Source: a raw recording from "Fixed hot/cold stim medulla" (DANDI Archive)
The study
The authors use two-photon calcium imaging in live larval zebrafish while flowing water is warmed and cooled, to ask how neurons of the medulla (hindbrain) represent hot and cold stimuli.

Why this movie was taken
It is one of many optical planes, recorded one after another, each during its own run of about the same 18 min temperature sequence. This is fish 85, 6 days post fertilisation, nac -/-; Elavl3-H2B:GCaMP6s, plane index 17, aimed at the medulla; neighbouring regions may be in the field. The indicator sits in neuronal nuclei, and each small spot is a nucleus that brightens when its neuron is active. One grey panel, 0.893 µm per pixel, 171 frames, 0-1068 s, each a 6.3 s average (15 raw frames), so faster events are blurred. Approximate temperature: near 24.5 °C to 27 s; 18.4 at 77 s; 25.1 at 102 s; 30.8 at 160 s; 34 at 215-225 s; near 32.3 at 250-318 s; cooling to 18 by 414 s, held to 496 s; near 25 at 539-626 s; near 32 at 660-732 s; 25.2 at 809 s; near 18 at 920-970 s; 29 at 1005-1021 s; 25.2 at 1051 s; 30.1 at 1068 s. Smoothed, fixed contrast, no motion or bleaching correction; fine speckle is photon noise, focus may drift, and orientation may be rotated or mirrored.

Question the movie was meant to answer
Does nuclear calcium signal in this plane change with water temperature, and if so where, when and in which direction?

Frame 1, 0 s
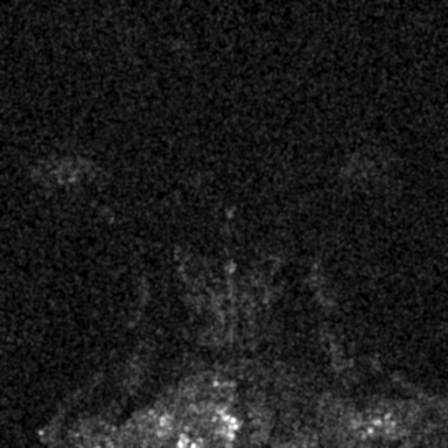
This is the brain of a 6-day zebrafish larva, in which neurons carry GCaMP6s tethered to histone H2B. When a neuron fires, calcium enters the cell and spreads into the nucleus, so the nucleus brightens and then fades over seconds. From other work in larval zebrafish, sensory neurons of the trigeminal ganglia detect water temperature at the head and excite hindbrain neurons, which transform absolute temperature and its rate of change into signals that steer swimming. The experiment will swing the water between about 18 and 34 °C and ask which neurons follow warming, cooling or a held level.

At present the water is near 24.5 °C, so this is the baseline. Strongly fluorescent nuclei crowd the tissue at one edge of the field, in clusters beside the midline and farther out on one side. Much fainter tissue flanks a thin midline seam, with dim bands lateral to it, and a weak patch lies far out on each side, one brighter than the other. These patches are possibly cranial ganglia, but orientation and depth leave that open. One frame cannot separate ongoing firing from high indicator expression, and the left-right difference may simply reflect a tilted plane. Only changes over time will show responses.

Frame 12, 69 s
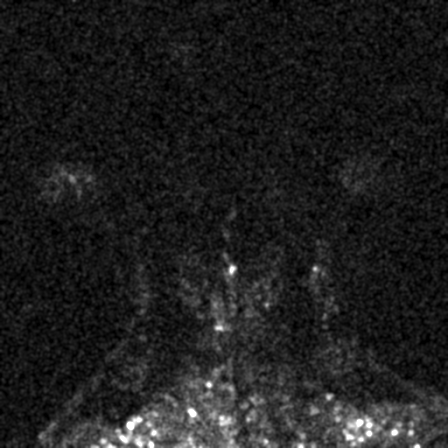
Cooling now coincides with recruitment of many neurons. The water began to fall after about 27 s and is nearing its 18 °C low, and between 57 and 69 s many nuclei in the densely labelled tissue brighten on both sides of the midline, most strongly in two lateral clusters. This late onset suggests that these neurons need strong cold, or that they integrate input for tens of seconds; slow nuclear calcium adds some lag.

A single midline nucleus behaves differently. It is already brightening at 12-25 s, before the recorded cooling, climbs further to a plateau by about 37 s and stays bright, as sustained firing would produce. Cooling may strengthen it, but its first rise is spontaneous, or the temperature times are slightly late. By 69 s another nucleus beside the midline and one in a lateral band have joined. A spot in one possible ganglion flares at 25 s, also before cooling, and fades by 50 s; the ganglia show no clear cooling response.

The clusters bright at 0 s had already changed before cooling, so some activity is spontaneous. Tissue outlines also shift slightly, so focus drift may contribute, and a startle or swimming attempt could also recruit both sides. Repeated coolings will test this.

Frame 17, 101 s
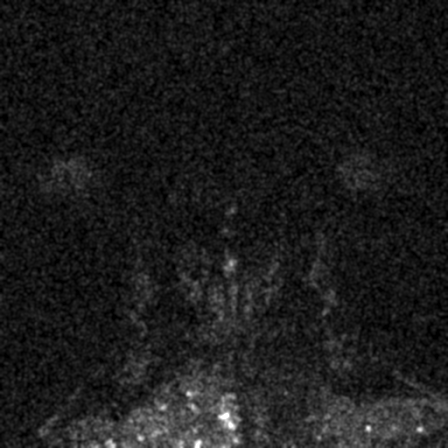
The cold-recruited neurons fall quiet as the water rewarms. The two lateral clusters in the dense tissue are strongest at 75-82 s, around the 18.4 °C low at 77 s, then fade by 94 s, leaving only a few bright nuclei at 101 s, near 25 °C. Rise and fall on both sides fit a cold response, but falling temperature and low temperature ended almost together, so rate and level coding remain unseparated.

Individual neurons stop at different times. The second midline nucleus is lost by 82 s, while the lateral-band nucleus stays bright through 88 s and is gone by 101 s. The early midline nucleus dims but persists, through slow calcium clearance or continued firing.

Meanwhile a cluster beside the midline in the dense tissue brightens from 94 s, on one side only. These neurons may be driven by warming or released from cold inhibition; they may also be spontaneously active, as clusters there were bright at baseline. Tissue texture also changes, so focus drift may exaggerate some losses and gains.

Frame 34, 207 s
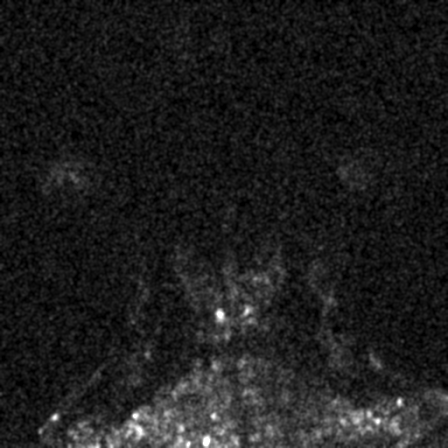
Neurons on both sides of the midline fire together in brief bursts as the water warms. At 157 s, near 30 °C, many dense-tissue nuclei and several medial ones light up, more strongly on one side, and most are quiet by 163 s. At 207 s, as the water nears its 34 °C peak, a symmetrical pair of medial nuclei and many dense-tissue nuclei flare together. One of the pair was also active at 157 s. Synchronous bursts of this kind fit swimming or escape attempts provoked by warming, and the brain shifts abruptly by about 2.5 µm at 207 s, as body movement would cause. The seam blurs, so a depth change may add some nuclei.

The midline nucleus fades to tissue level by 113 s, partly recovers around 119-138 s as the water slips from 25 to 24 °C, and does so more weakly near 194 s, again after slight cooling, near 29 °C. Small falls in temperature may therefore drive it, although the brain was also settling back into position.

The one-sided midline cluster, active since 94 s, weakens by 138 s, flares again at 151 s and is quiet by 163-170 s. That favours intermittent spontaneous firing over the warming drive suggested earlier. The possible ganglia show no clear heat response.

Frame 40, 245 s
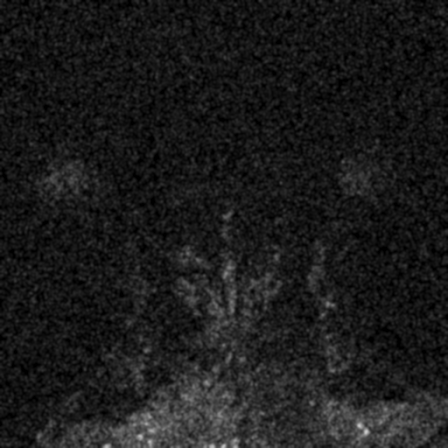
The medial pair does not stay active through the heat. Both nuclei fall almost to tissue level by 214 s, just as the water reaches its 34 °C peak, and do not return by 245 s near 32 °C. This argues against a sustained heat signal in these cells. One member had already fired at the same place in the 157 s burst, so the pair more likely belongs to the plane and fired briefly than was carried through it by a shift. A loss this fast means the firing was short and that nuclear calcium cleared within several seconds.

The dense tissue follows closely: scattered nuclei remain bright at 214-220 s, but both lateral clusters are back near baseline by 226 s. That fits the end of a single burst, as after a swimming attempt, more than neurons that follow the held warmth. The midline seam sharpens over the same period, so settling of the brain in depth may exaggerate the loss. The possible ganglia remain dim, with no clear response to the held warmth.

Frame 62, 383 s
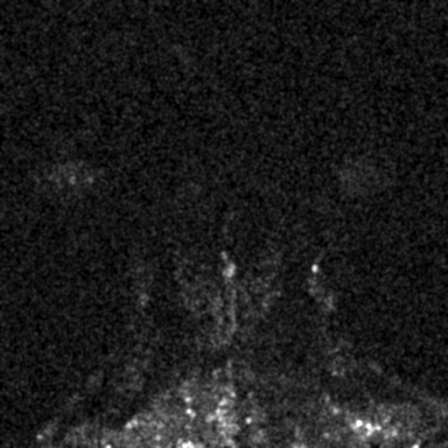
Renewed cooling again recruits the midline nucleus first and the wider population later. Through the held warmth, near 32 °C to 318 s, this nucleus stays close to tissue level. The dense tissue is mostly quiet, but at 295 and 307 s the medial pair of the 207 s burst fires again, and at 307 s medial-band and dense-tissue nuclei on both sides flare with it for a single 6 s step. Its return in steady warmth means that rising temperature is not required, and supports a brief motor or arousal burst.

The midline nucleus starts to strengthen at 320-332 s and is clearly bright by 339 s, when steady cooling would put the water near 29 °C. Because that is warmer than the 24.5 °C baseline at which it was dim, the neuron probably reads falling temperature, or cooling relative to recent warmth, rather than absolute cold.

In the dense tissue, a few nuclei brighten by 339-358 s, then many on both sides by 383 s, at perhaps 22-23 °C. The lateral-band nucleus of the first cooling joins between 370 and 383 s. This delay fits a colder threshold or slow integration. Repetition weakens a purely spontaneous explanation. The possible ganglia show no clear response.

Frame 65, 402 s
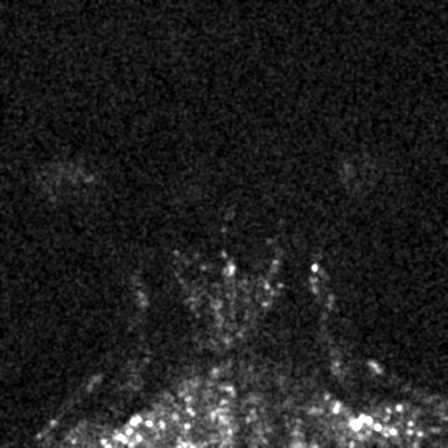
As the water falls toward 18 °C, cold-recruited neurons join in growing numbers, and the strongest growth is in the two lateral clusters of the dense tissue. Both clusters build steadily from 390 to 402 s, when a steady ramp would put the water near 21.5-20 °C. The first cooling recruited them at roughly similar temperatures but sooner after its onset, so a cold threshold now looks likelier than a fixed integration delay, with rate still possibly contributing.

A small pair of nuclei just outside the dense tissue is faint at 390 s, bright by 396 s and stays bright, as continued firing would produce. The midline and lateral-band nuclei also remain bright.

At 402 s, many small nuclei sharpen together in the medial bands on both sides while the midline seam softens, so a depth shift probably contributes there, although late recruitment is possible. The possible ganglia change only in texture. The coming hold at 18 °C should separate cold level from falling temperature.

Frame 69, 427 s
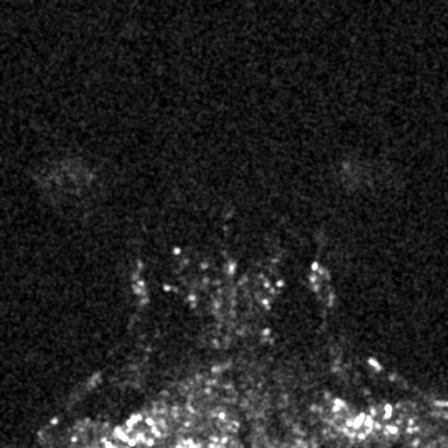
More neurons join on both sides as the water reaches 18 °C at about 414 s, and those already recruited mostly stay active into the hold. In the medial bands, one nucleus at the outer edge and a small group on the opposite side are bright by 408 s and persist to 427 s. Another nearer the dense tissue joins at 415 s, along with several in the lateral band opposite the one recruited earlier. Such staggered, lasting onsets favour late recruitment over the depth shift suggested at 402 s for these cells, although depth may still affect fainter ones.

A midline nucleus beyond the medial bands does the opposite: it brightens suddenly at 408 s and has largely faded by 427 s, so it fires briefly as the water nears its low point rather than through the hold.

One outer medial nucleus is only faint at 415 s but builds through 427 s, after cooling should have stopped. This suggests drive by cold level or slow integration, with calcium lag contributing. The lateral clusters in the dense tissue remain strong, and the midline nucleus stays bright but slightly weaker. Thirteen seconds of hold is too short to exclude slow calcium clearance. The possible ganglia show no clear response.

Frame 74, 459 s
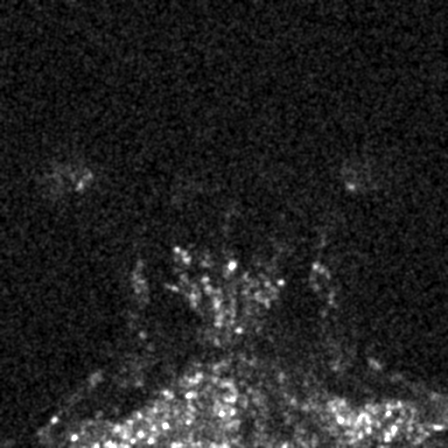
The cold-recruited population divides as the water is held at 18 °C. Many lateral-band nuclei and the two lateral clusters of the dense tissue weaken from about 440 s, which fits adaptation or loss of drive from falling temperature. The midline nucleus instead strengthens by 440 s and stays bright at 459 s, some 45 s after cooling ended. Slow calcium clearance cannot easily explain that, so the earlier falling-temperature reading is incomplete: this neuron may combine cooling with cold level, or adapt very slowly. An outer medial nucleus also persists.

Other neurons join late. A nucleus near the midline, closer to the dense tissue, is active from 433 s and strongest at 459 s, while a one-sided medial group in the dense tissue brightens. In the possible ganglia, one nucleus on each side brightens from 440 s, peaks together at 446-452 s and is dimming by 459 s. This is their first matched change, and neither is the spot that flared before the first cooling. Prolonged cold or a movement attempt could cause it, and the smooth rise and fall over several frames looks like calcium; the broad sharpening of the medial bands by 459 s keeps a depth shift in play.

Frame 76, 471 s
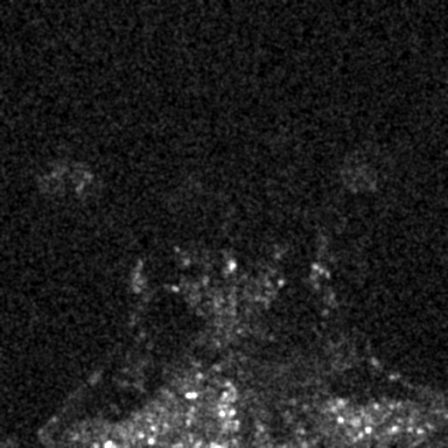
Much of the population falls quiet although the water is still held at 18 °C, so constant cold does not sustain most of this activity. Medial-band nuclei on both sides fade in steps through 465 and 471 s, and many lateral nuclei of the dense tissue dim too. Adaptation, or the end of a brief bout of activity such as a swimming attempt, followed by slow nuclear calcium clearance would fit. The spots in the possible ganglia are lost as well, so a depth shift reversing the sharpening seen at 459 s may contribute.

A minority persists, arguing against a uniform loss of signal. The midline nucleus remains bright nearly a minute into the hold, strengthening the case for cold-level drive or very slow adaptation. Small lateral-band groups and a one-sided medial group in the dense tissue, including an adjacent pair, also stay bright. The late-joining nucleus near the midline fades almost to tissue level, so its response was transient; one outer medial nucleus weakens by 471 s.

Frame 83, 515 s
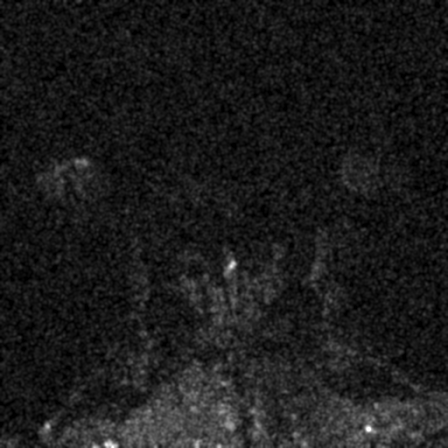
Most of the remaining cold-recruited neurons fall quiet before rewarming begins. In the one-sided medial group of the dense tissue, the adjacent pair dims by 484 s and is near tissue level by 490 s, while the water is still at 18 °C. Rewarming therefore cannot explain this loss; adaptation, or the end of a bout, fits better.

The midline nucleus outlasts them. It stays bright to 503 s, over 80 s into the hold, then dims modestly by 515 s, after warming starts near 496 s. That supports sustained cold drive, now perhaps being withdrawn. One lateral-band group fades in steps and loses its last distinct nucleus by 515 s. A nucleus in the dense tissue opposite the quieted pair persists.

By 503 s, a spot brightens at the edge of one possible ganglion, as does another at the far lateral margin of the dense tissue; both then weaken. The timing suggests a brief warming-onset response, but both are on one side, and a movement or depth shift could produce them. Only repeated warming can tell.

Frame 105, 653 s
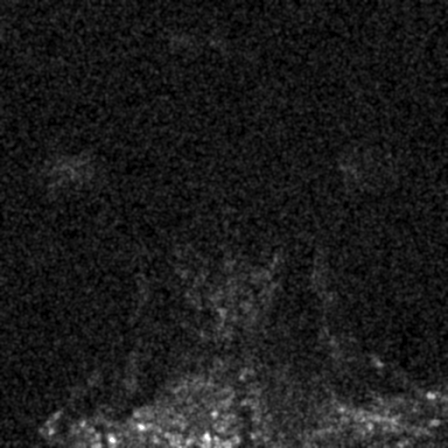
The midline nucleus loses its signal as its cold drive is withdrawn. Bright at 515 s, it is close to tissue level by 540 s, near 25 °C, and does not recover its earlier brightness during the mild hold. Together with its sustained activity at 18 °C, this supports a cold-responsive neuron, although its activity near 29 °C while cooling means that a fixed cold threshold alone cannot explain it.

During the hold, the dense tissue is mostly quiet, with scattered nuclei firing intermittently. The midline nucleus beyond the medial bands that fired briefly at 408 s flares at 547 s in steady mild water and fades over some 30 s, so its firing is not tied to cold.

As the water warms toward 32 °C, the medial pair fires twice, at 635 and 647 s and about 27 and 30 °C, falling nearly silent between. Dense-tissue nuclei, including one at the far lateral margin, flare with it. The same pair led the 207 and 307 s bursts, so these are repeated brief events, probably swimming attempts, rather than a graded heat signal. By 653 s the pair is quiet and the seam blurs, so depth also shifts. A margin nucleus brightens then, but opposite the one active at 503 s, which weakens the proposed warming-onset response.

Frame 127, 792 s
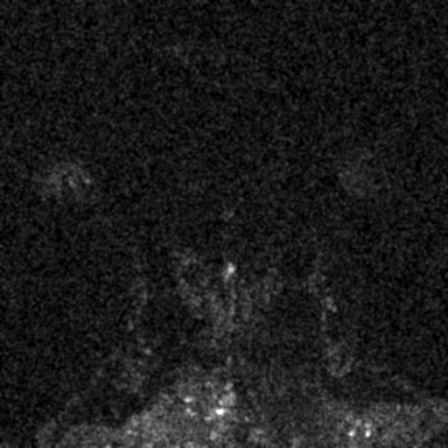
Cooling recruits the midline nucleus for a third time. Through the held warmth it is at most a diffuse patch, faintly visible by 722 s as the midline seam sharpens, so focus may contribute to that first trace. Once cooling starts after about 732 s it strengthens through 748 and 766 s and is compact and bright at 792 s, near 27 °C on a steady ramp. This is again warmer than the baseline at which it was dim, so falling temperature, or cooling relative to recent warmth, must help drive it.

Dense-tissue activity largely fades by 678 s although the water stays near 32 °C, so warm level does not sustain it. The medial pair beside the seam then fires again, building at 697 s and peaking at 704 s together with scattered medial-band and dense-tissue nuclei on both sides, and is almost silent by 710 s. This burst comes in steady warmth with little displacement of the brain, so neither warming nor a depth shift explains it well; a motor or arousal burst fits better.

By 792 s, nuclei beside the midline and in the opposite lateral cluster of the dense tissue brighten. These may be early cooling responses, but the midline cluster has also fired intermittently before. The possible ganglia show no clear response.

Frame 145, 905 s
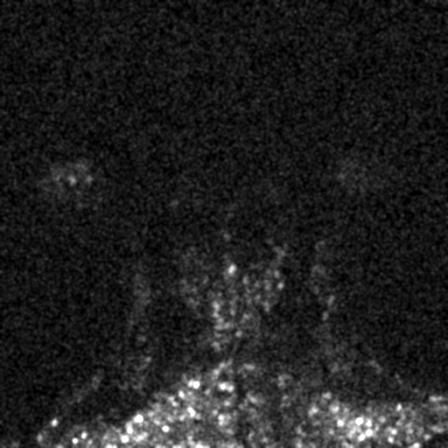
The wider population joins late and abruptly in this third cooling. Dense-tissue and medial-band nuclei are mostly quiet at 886 s, and between 899 and 905 s many on both sides switch on within one 6 s step, when a steady ramp would put the water near 20 °C. They stayed quiet while the water fell from 32 to 24 °C, so falling temperature alone does not recruit them. All three coolings thus recruit the dense tissue mainly below about 21 °C, favouring a cold requirement over a fixed delay. Onset is later and steeper than in the second cooling, however, so the threshold is not strict. A swimming attempt could recruit many neurons at once, and the altered tissue outline suggests a depth shift adds to the change.

The midline nucleus stays bright throughout, so its drive is separate from this burst. It holds its signal from 809 to 869 s, when the water barely cools at 24-25 °C, although it was dim in the earlier 25 °C hold reached by warming. Its response therefore depends on thermal history. The dense-tissue cluster beside the midline instead fades between 829 and 867 s, making intermittent firing likelier than the early cooling response suggested at 792 s. Spots in one possible ganglion are clearer by 905 s, but without a matching change opposite.

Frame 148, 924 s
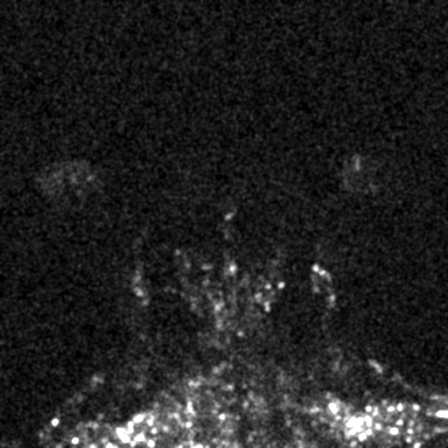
The population reorganises as the water reaches about 18 °C: lateral neurons are recruited while part of the burst seen at 905 s fades. In one lateral band, adjacent nuclei appear by 911 s and strengthen through 924 s; the opposite band follows by 917 s. A small group at the outer edge of one medial band also sharpens and persists, and both lateral clusters of the dense tissue intensify. The midline nucleus beyond the medial bands brightens again by 924 s, as it did on reaching 18 °C in the second cooling. Similar late recruitment there supports a deep-cold requirement for the lateral neurons, although falling temperature and calcium lag may still contribute.

Near the midline, a bright pair in the dense tissue holds to 911 s but is mostly lost by 917 s, and the medial dense tissue dims broadly. This opposite change rules out a uniform gain in signal and suggests that part of the 905 s burst was a brief bout or a depth shift. The midline nucleus stays bright. A nucleus in one possible ganglion emerges as those opposite fade; it is not the one active in the second hold, so tilt, drift or unrelated firing is as likely as a cold response.

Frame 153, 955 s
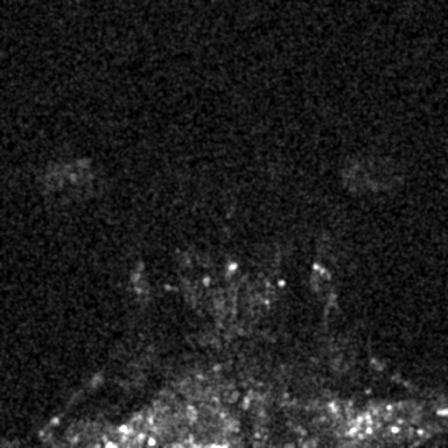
The cold-recruited population splits again while the water is held near 18 °C, as it did in the second hold. The lateral clusters of the dense tissue stay strong to 942 s, then weaken on both sides by 949-955 s. Many medial-band and lateral-band nuclei fade more gradually. Adaptation, or loss of drive from falling temperature, would explain this in constant cold, though the smoother look of the dense tissue leaves some depth shift possible.

A few neurons instead hold or gain activity. The midline nucleus dips at 936 s but is bright again through 955 s, and an outer medial nucleus strengthens by 936 s and persists as its neighbours fade. A medial nucleus on the opposite side emerges at 942 s and remains visible. The leading nuclei of one lateral band also stay bright. Sustained cold probably drives this minority, with slow integration in the late joiners.

The spot in one possible ganglion is lost by 942 s despite continued cold, so it was not a sustained cold response.

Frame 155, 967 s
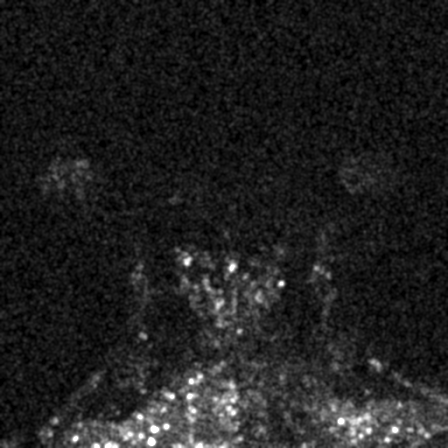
A second wave of neurons joins late in the 18 °C hold, before the expected rewarming near 970 s. In the medial bands, a small outer group on one side emerges at 961 s and strengthens by 967 s, with weaker gains around it and opposite. At 967 s, many nuclei in the medial dense tissue on that same side brighten together, stopping sharply at the midline. In the second hold, a one-sided dense-tissue group and the medial bands also brightened some 30-45 s after the water reached 18 °C. Slow integration of cold or a cold-provoked swimming attempt could explain this, but abrupt, one-sided sharpening also fits a shift of a tilted plane.

The midline nucleus and outer medial nucleus stay bright, supporting sustained cold drive. The leading lateral-band nuclei now weaken, and the medial nucleus that emerged at 942 s loses distinctness, so neither response is fully sustained. The possible ganglia show no clear response.

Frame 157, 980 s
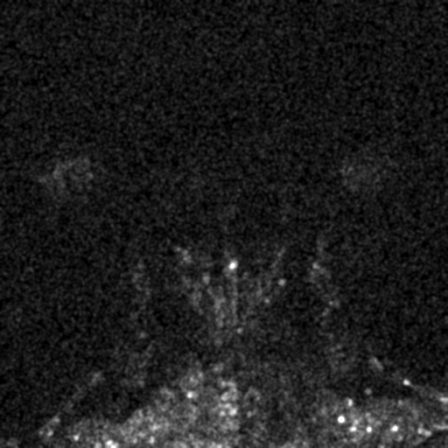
Much of the late-hold activity collapses around the start of rewarming, but not in every neuron. In the medial bands, the outer group on one side and the outer nucleus opposite dim stepwise through 974 and 980 s. The water has reached only about 19 °C by 980 s, so the outer group, mostly lost by then, is more likely ending a brief bout or adapting than losing cold drive; the slower outer nucleus may be starting to lose it. The one-sided dense-tissue wave also fades at 974 s and is largely lost by 980 s, so it was brief. The midline seam sharpens meanwhile, so a depth shift may exaggerate these losses.

The midline nucleus remains bright, as it did early in the previous rewarming. Several nuclei in the opposite lateral cluster of the dense tissue also persist, arguing against a uniform loss of signal.

A nucleus at the far lateral margin on that side brightens strongly at 974 s and remains bright at 980 s. It began to rise at 967 s, before rewarming, and had fired at 929-942 s in the cold, and it is a different cell from those active at this margin around the two earlier warmings. A warming-onset response is therefore not supported.

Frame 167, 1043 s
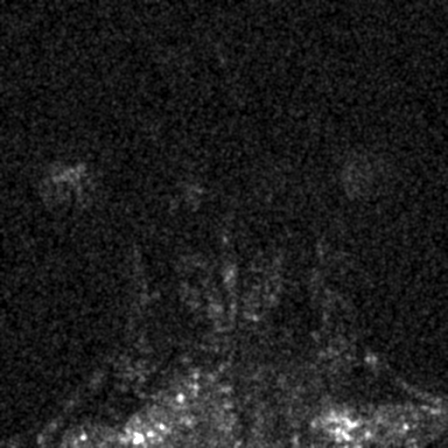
The midline neuron loses its cold drive again. Its nucleus dims sharply by 993 s, when the water is near 24 °C, and is close to tissue level by 999 s, so withdrawal on rewarming repeats. A diffuse patch returns at its position by 1030-1043 s, after renewed cooling begins at about 1021 s. That fits a response to falling temperature, though it is too blurred to identify securely as the same nucleus.

The two lateral clusters of the dense tissue brighten together at 1005-1011 s near 29 °C, joined by medial-band nuclei at 1011 s, fall quiet by 1018-1024 s and are bright again at 1043 s near 26 °C. These clusters therefore do not need deep cold. The brain jumps by about 2-3 µm as each burst appears, at 1005 and 1043 s, so swimming attempts probably recruit them, although faint tissue newly visible beside the midline at 1043 s suggests a depth shift as well.

The far lateral margin nucleus fades by 993 s, so its response was transient. One possible ganglion shows a brief spot at 1030 s near 28 °C, at the position of the nucleus that fired at 446-452 s in the cold hold, so that neuron is not selective for cold.

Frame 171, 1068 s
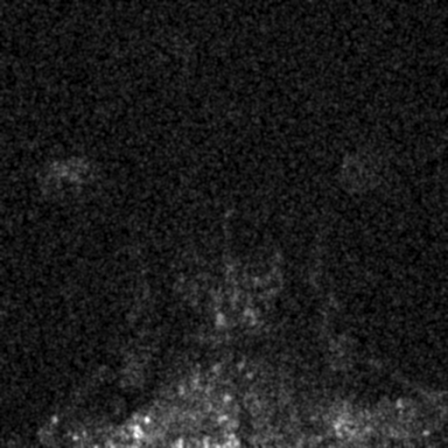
The midline neuron's last response tracks the brief cooling and ends on rewarming. Its patch is more compact at 1049 s, around the 25.2 °C low, weakens by 1062 s and is near tissue level at 1068 s, near 30 °C. That makes it likelier to be the same nucleus as before, again driven by falling temperature without deep cold.

The lateral dense-tissue clusters fade mostly by 1049 s, before warming could account for it, so their 1043 s flare was brief, perhaps a swimming bout. A one-sided midline cluster then flares at 1055 s, as it has done intermittently.

At 1068 s, the medial pair lights up again, at the same places beside the midline as in the bursts at 207, 307, 647 and 704 s, and dense-tissue nuclei brighten with it. Two of those bursts came during warming and two in steady warmth, so the pair's neurons probably take part in brief motor or arousal events that are common in warm water, rather than reporting the rise itself. The seam softens, so depth may modify the signal, and the recording ends before persistence can be tested. The midline neuron's cooling response is thus the clearest here; the possible ganglia show none.

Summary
From other work, trigeminal sensory neurons detect water temperature and excite hindbrain neurons, which transform its level and rate of change into signals that steer swimming. In this plane, calcium entering active neurons reached nuclear GCaMP6s and showed mainly cold-linked activity. A midline neuron strengthened early in each long cooling (to a plateau by 37 s, from 320-339 s and from 748 s), although its first rise began at 12-25 s, before the recorded cooling. It stayed active through both 18 °C holds and lost most of its signal on rewarming (by 540 and 999 s). A wider population in the dense tissue, medial bands and lateral bands joined later, mostly below about 21 °C (57-82, 383-427 and 905-924 s). Much of it faded while the water was still near 18 °C, suggesting adaptation, loss of falling-temperature drive or the end of a motor bout. In milder and warm water, activity came mainly as brief synchronous bursts, often including the same symmetrical medial pair (207, 307, 635, 647, 704 and 1068 s). No neuron clearly sustained a heat response.

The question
The movie answers yes for cold and only partly for heat. Nuclear calcium rises during cooling and cold and falls on rewarming, most convincingly in the midline neuron: bright at 383, 515 and 924 s, near tissue level at 540, 999 and 1068 s. About 150 of some 260 fluctuating nuclei became clearly active below 19 °C, on both sides. This is not simply cold brightening the indicator: most fluctuating nuclei followed warmth in another fish of the dataset given nearly the same sequence. Cold is not the only drive, however. The lateral dense-tissue clusters also flare at 157, 207, 1005-1011 and 1043 s in warmer water. Several of these bursts coincide with abrupt displacement of the brain, so swimming attempts probably contribute. The possible ganglia show no reproducible temperature response. Uncorrected motion, unrecorded swimming and one fish prevent a clearer answer, and the regions cannot be named securely.

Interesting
The midline neuron may combine falling temperature with cold level. It activates at about 27-29 °C during cooling, holds its signal through a near-plateau at 24-25 °C reached by cooling (809-869 s), yet is dim at 25 °C reached by warming (559-621 s), and remains active over 80 s into constant 18 °C. Confidence is moderate; very slow adaptation could mimic a level signal, and the brain shifts slightly as temperature changes. Cooling steps of different rates and endpoints, with longer holds and motion-corrected traces, would separate these.

The medial pair fires in single 6 s steps at the same places in at least six bursts, during warming and in steady warmth, and more weakly in cold. Such symmetrical, all-or-none events fit premotor neurons active during struggles or swimming bouts. Confidence is moderate that they are real firing, since they occur at different brain displacements, and low about function. Tail recording would test it.

Some neurons join late in constant cold (about 433-459 and 961-967 s), as others fade. They may integrate cold slowly or signal growing drive to swim. Confidence is low because one-sided sharpening could reflect a tilted plane shifting. Volumetric imaging with tail recording would test this.

